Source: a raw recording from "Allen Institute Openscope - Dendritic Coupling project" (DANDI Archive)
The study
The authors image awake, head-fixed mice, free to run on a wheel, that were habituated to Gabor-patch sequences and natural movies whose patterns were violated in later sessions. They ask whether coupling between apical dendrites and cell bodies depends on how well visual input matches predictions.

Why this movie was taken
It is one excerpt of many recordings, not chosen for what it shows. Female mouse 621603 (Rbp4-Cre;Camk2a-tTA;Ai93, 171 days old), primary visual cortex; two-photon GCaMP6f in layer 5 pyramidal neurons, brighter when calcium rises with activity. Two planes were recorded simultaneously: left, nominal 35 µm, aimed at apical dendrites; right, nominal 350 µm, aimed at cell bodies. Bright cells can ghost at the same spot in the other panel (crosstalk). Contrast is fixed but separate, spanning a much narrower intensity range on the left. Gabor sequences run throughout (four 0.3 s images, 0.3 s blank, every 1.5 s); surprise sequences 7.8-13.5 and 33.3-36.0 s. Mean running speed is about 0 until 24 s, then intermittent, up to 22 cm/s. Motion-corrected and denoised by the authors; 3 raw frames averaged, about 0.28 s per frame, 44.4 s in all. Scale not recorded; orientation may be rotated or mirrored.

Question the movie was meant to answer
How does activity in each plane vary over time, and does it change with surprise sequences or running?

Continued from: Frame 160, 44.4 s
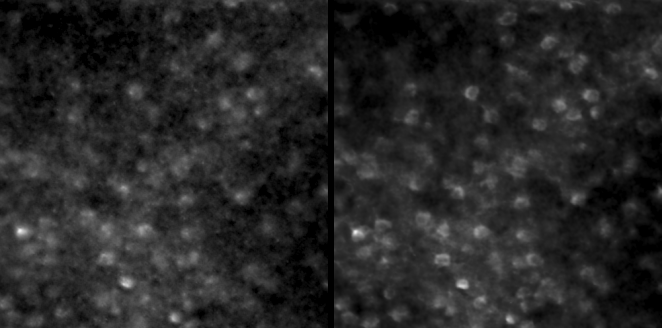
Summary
Layer 5 pyramidal neurons carry visual cortex output. Feedforward drive reaches them largely near the soma and feedback largely at the apical tuft, and dendritic calcium spikes can link the two (known from other work). Here, GCaMP6f shows somatic calcium rising in sparse, asynchronous bursts that usually clear within about a second. Firing was scattered while the mouse sat still (0-21 s), including the first surprise block. From about 21.5 s more neurons joined in, and from 24 to 42 s, the period of intermittent running, bursts were about three times as frequent (roughly 5 against 1.6 per second across the field). They came in waves at 24-25, 27-28 and 33-35 s and subsided when running stopped. At most six cells began to rise in any one frame. Many of the flares came from the same cells returning, above all a left-edge neuron that fired at 12.0, 21.5, 28 and 32 s and then stayed active from 34.6 s. The superficial plane repeated somatic events at matching positions with no consistent lead or lag, sometimes including a process. In two other sessions from this mouse that plane resolves thin dendritic segments and looks quite unlike the somatic plane; here it resolves none and its average picture is nearly a copy. Its spots are therefore almost entirely crosstalk. Only a very faint, featureless haze, strongest near 8-9 and 22 s and again near 29 s, lacked a somatic match.

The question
The movie answers this partly for somata and not for dendrites. Somatic activity varies by turnover among individual cells, as the different active sets at 23.7, 30.4 and 35.2 s show. The first surprise block, with the mouse still, changed nothing visible: bursts were as rare as before it and rarer than after it. The second had the most frequent bursts of the movie, but its start coincided with the fastest running (mean 22 cm/s). Burst rate tended to be higher in fast than in slow stretches after 24 s. Running-related arousal is thus the better supported influence, in line with other studies of layer 5 (PMC6974354, PMC11281783), but it rests on one bout-rich period, and some cells had already brightened by 21.5 s. Most cells that flared strongly in a surprise block also did so under familiar sequences. Other work finds that single layer 5 cells can prefer pattern violations (PMC10860604), so small or cell-specific effects need traces from many trials. The superficial haze rose before both the first surprise and running, and did not rise in the second surprise. Tuft activity, and hence coupling, cannot be judged.

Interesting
1. The left-edge neuron fired repeatedly through the movie and stayed active with rebounds from 34.6 to 44.4 s, while most bursts were brief. It might be a burst-prone subtype or receive sustained drive. The repeated rises are clear; the cause is unknown. Its flare at 12.0 s, which fell within a surprise block, is therefore unremarkable for this cell. Electrophysiology, subtype labelling and repeated sessions would test this.

2. Thin processes close to the soma lit up with the upper-right burst (31.0-31.3 s), and a stout one with the right-side burst (40.2 s). Both dimmed faster than their somata. Yet smaller or shorter bursts of the same two cells (33.8 and 35.8 s) lit the right-hand and the stout process little or not at all. Spikes may load proximal dendrites or axon only when a burst is strong enough. My confidence is moderate for the upper-right cell and low for the right-side one, where a neighbour may overlap. Faster imaging with single-cell reconstruction would help.

3. Separate groups flared about half a second apart (26.8 and 27.4 s), and other handovers approached the 0.3 s image duration (31.8-32.7 s). Ensembles may be tuned to successive Gabors, but burst onsets across the movie showed no significant preference for a phase of the 1.5 s sequence. My confidence is low. Aligning many trials to image onsets, shuffling image order and comparing blank screens while accounting for running speed would test it.

